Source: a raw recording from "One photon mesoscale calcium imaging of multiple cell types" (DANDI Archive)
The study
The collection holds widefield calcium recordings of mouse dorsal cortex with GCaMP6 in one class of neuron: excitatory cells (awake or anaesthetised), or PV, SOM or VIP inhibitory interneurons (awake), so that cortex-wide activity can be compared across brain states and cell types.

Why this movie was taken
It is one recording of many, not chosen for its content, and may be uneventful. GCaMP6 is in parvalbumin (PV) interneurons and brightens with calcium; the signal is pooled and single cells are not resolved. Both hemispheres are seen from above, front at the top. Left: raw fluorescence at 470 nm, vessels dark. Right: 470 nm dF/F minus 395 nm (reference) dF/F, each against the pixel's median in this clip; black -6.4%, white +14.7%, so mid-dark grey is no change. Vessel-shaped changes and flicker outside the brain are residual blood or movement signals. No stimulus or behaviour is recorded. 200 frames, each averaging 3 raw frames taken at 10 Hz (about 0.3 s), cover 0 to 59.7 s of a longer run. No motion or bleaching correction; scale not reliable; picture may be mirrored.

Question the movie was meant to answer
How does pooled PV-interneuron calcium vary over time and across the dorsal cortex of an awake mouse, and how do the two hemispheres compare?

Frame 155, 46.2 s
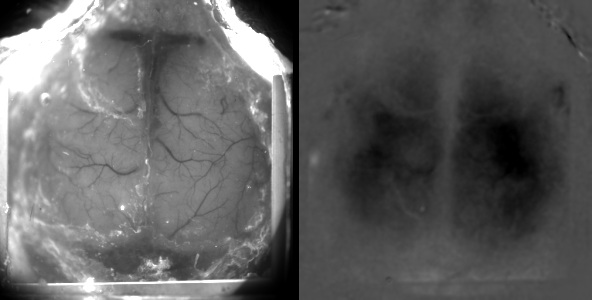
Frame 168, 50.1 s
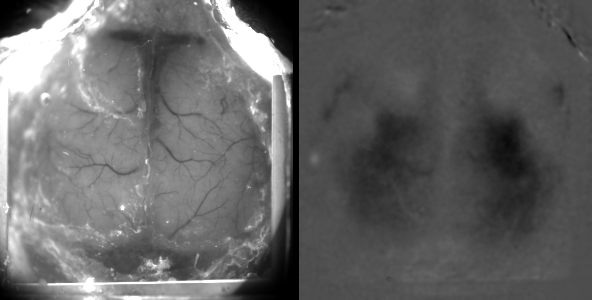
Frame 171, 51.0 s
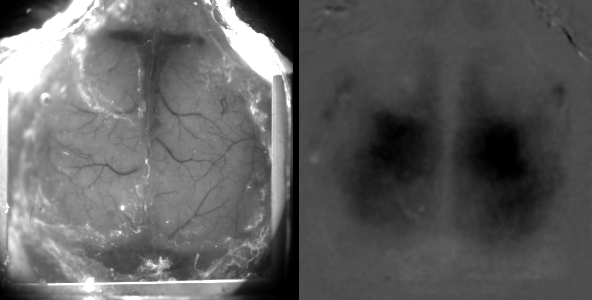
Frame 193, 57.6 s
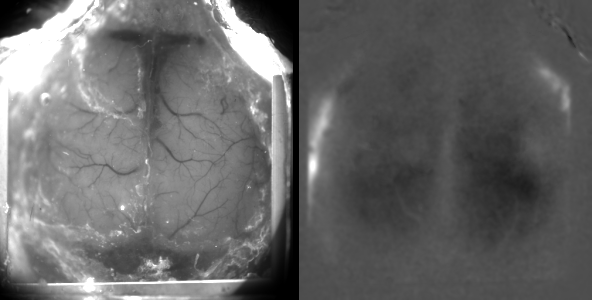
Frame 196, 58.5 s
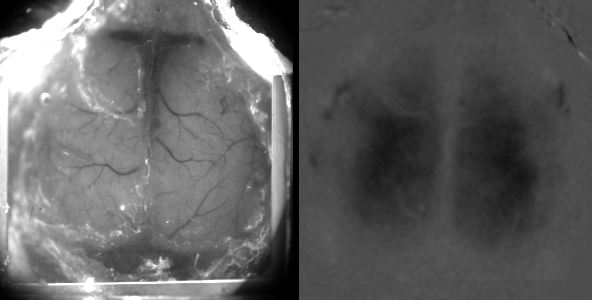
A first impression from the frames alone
PV calcium stays far below its pre-bout level for about 14 s after the long bout. Seen: after the roughly 14 s bout, the corrected signal falls below any earlier dip by 46.2 s and reaches the display floor in places. Partial recoveries near 50.1, 54.6 and 57.6 s each fail. Known from the notes: raw 470 nm fluorescence is 5-9% low in the cores while the reference is only 2-4% low and recovering, and the raw signal drops again within 0.6 s at 51.0 s. Inference: drive to PV cells may be withdrawn below baseline after sustained engagement, through reduced thalamic drive, synaptic depression, an arousal change or inhibition from other interneurons. A slow blood, bleaching or position offset could add to it, so the absolute depth is uncertain.

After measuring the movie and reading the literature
PV-cell signal sinks below baseline after long bout
After a roughly 14-second burst of strong activity, the pooled signal from PV inhibitory neurons fell below its earlier level across much of one mouse's cortex and stayed low to the end of the clip; two of three PV mice showed this after one long burst each, but slow blood changes may explain much of it.

What could undermine this comes first. Slow blood signals were not excluded, and the decisive controls (GFP mice, haemoglobin wavelengths, body video, the full run) are not available. A slowed copy of the reference, with settings fitted only in mouse PV03, removes 62-84% of the raw 470 nm drop in the main movie.

What is seen: PV interneurons in PV02 are strongly driven for about 14 s, and afterwards the signal settles below its former level until the clip ends. The cores are 2.9 and 4.5% lower in the corrected signal, and 78% of cortical pixels average below their lowest pre-bout value. Raw 470 nm falls too, image shift is at most about 0.02 px, and the choice of pre-bout window does not matter. The midline is largely spared. At 57.6 s the left core touches its pre-bout mean.

Counts limit the claim. Two of three PV mice show it, after two of three long bouts: PV03 repeats it for about 22 s, whereas PV04 returns to the same floor after every bout, including one of 12.9 s. The single SOM bout is followed by a small, short dip that a stronger reference removes. The excitatory mouse ends about 1% lower but its blood signal is as large as its calcium signal.

What caused it is untested. The drop is deeper where the bout was larger, in all three movies measured (r -0.64 to -0.72), which went against my first reading. Yet in PV02 tiles with no net bout response still fell 1.5%; in PV03 they fell only 0.5%. A cortex-wide change of state plus a local part, or regional differences in expression, would both fit. Fast fluctuations keep their size, so PV activity is not silenced; an offset has been added.

Could processing have produced it? Three-frame averaging cannot create a 13 s shift. The clip's own median shifts all times equally, so differences survive, but 'below zero' means little and one minute does not define true rest. The right-core floor hides some depth (15% of pixel-frames). Subtracting an unscaled reference could leave slow blood signal. Simple rescaling would need 2.4-9 times against a vessel estimate near 1 in three movies and 1.87 in the SOM mouse, but delayed models remain possible.

The nearest opened paper, PMC5883328, reports depolarisation then hyperpolarisation with running in several areas, in excitatory-cell voltage. What is left as new is the PV version, small in number. I put calcium as the main source at about 40%, blood about the same.

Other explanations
1. Slow haemodynamic or oxygenation residue supplies most, about 40%. For: delayed or smoothed reference (gain 1.3-1.9, with 4-10 s memory or 7 s lag in PV02) absorbs the whole mean shift when fitted to it, which is circular; parameters carried from PV03 to PV02 still absorb most of it. Against: the parameters do not transfer well in general (PV02 models overshoot by 1.2-3.2% in PV03 and leave -2.1 to -4.1% in SOM15); the reference is near baseline at the end while 470 is 4-5% low; PV04 shows nothing. The fit cannot separate blood from calcium because both follow the bout.
2. Sensor effect (acidification after activity, or calcium sensitivity of the 395 nm reference), about 10%. For: offset with fluctuations kept; deeper where the bout was larger. Against: in PV02 tiles without net bout response also fall. No direct test.
3. Local synaptic depression, lost thalamic drive or rebound inhibition in the engaged area, about 8%. For: tile correlation with bout size in 3 of 3 movies, and little undershoot in weakly engaged tiles of PV03. Against: PV03 has bouts about twice as large but a shallower drop; PV02 drops where the bout was absent.
4. Motion, focus or bleaching, about 2%. Shift 0.02 px or less, sharpness 6.66 vs 6.74; tissue behind the cortex does not fall.
5. Pre-bout period itself raised and the later level is true rest: a form of the calcium explanation that one minute cannot separate.

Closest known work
Nearest: PMC5883328 (opened), Effects of Arousal on Mouse Sensory Cortex Depend on Modality. Same: widefield awake mouse cortex; running filters in the limb area, auditory cortex and V1 are depolarisation followed by hyperpolarisation, some significant beyond 10 s, with a sensor described as largely immune to blood signals. Differs: excitatory-cell voltage, behaviour measured, filters rather than a level after a bout; barrel cortex is only hyperpolarised; the text also lists the limb area as monophasic. Left as new: only that pooled PV signal can sit below its pre-bout level for 14-22 s, in 2 of 3 PV mice.
PMC5030095 (opened): PV cells raised by locomotion in V1 (0.33 vs 0.13 dF/F in darkness); no post-bout undershoot in the passages read.
PMC12119086 (opened): calcium-insensitive GFP changes about 1% at locomotion onset; supports the blood rival; no long post-bout drop in the passages read.
PMC11785022 (opened): blood-volume undershoot 2-4 s after brief whisker stimulation; shorter, vascular, and would brighten rather than darken fluorescence.
PMC10238096 (opened): cholinergic and noradrenergic axons track whisking and walking; a possible mechanism, no PV data.
PMC10216262 (opened): SOM activity at running onsets; no post-bout undershoot in the passages read.
PMC7647397 (opened): passages returned did not bear on this.

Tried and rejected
- Position shift or focus: negligible.
- Artefact of subtraction alone: rejected, raw 470 falls as well.
- Instant rescaling of the reference: would need 2.4-9 times; vessel estimate 0.7-1.2 in three movies, 1.87 in SOM15.
- Slowed reference: NOT rejected.
- My first claim that the drop does not follow local bout size: withdrawn. Chosen regions suggested it, but 110 tiles per movie show r -0.64 to -0.72.
- Surround falling before the cores: seen in PV02 far lateral and right posterior regions, and in PV03 at 22.2-24.9 s vs 25.8-26.4 s; but a large jaw-side flash at about 23.4 s could disturb PV03, and its left far-lateral region kept only -0.25%.
- Fluctuation loss: none after removing edge effects; PV03 1.41 to 1.56 and 1.75 to 1.58. The earlier fall from 2.4 to 1.6 came from the bout onset entering the filter.
- Lateral crescents: resemble jaw muscle in PV03; fast correlation with left core 0.45 before, 0.63 after. Scattered light not excluded; muscle identity is inference.
- Opening the main file as a second clip was not possible.

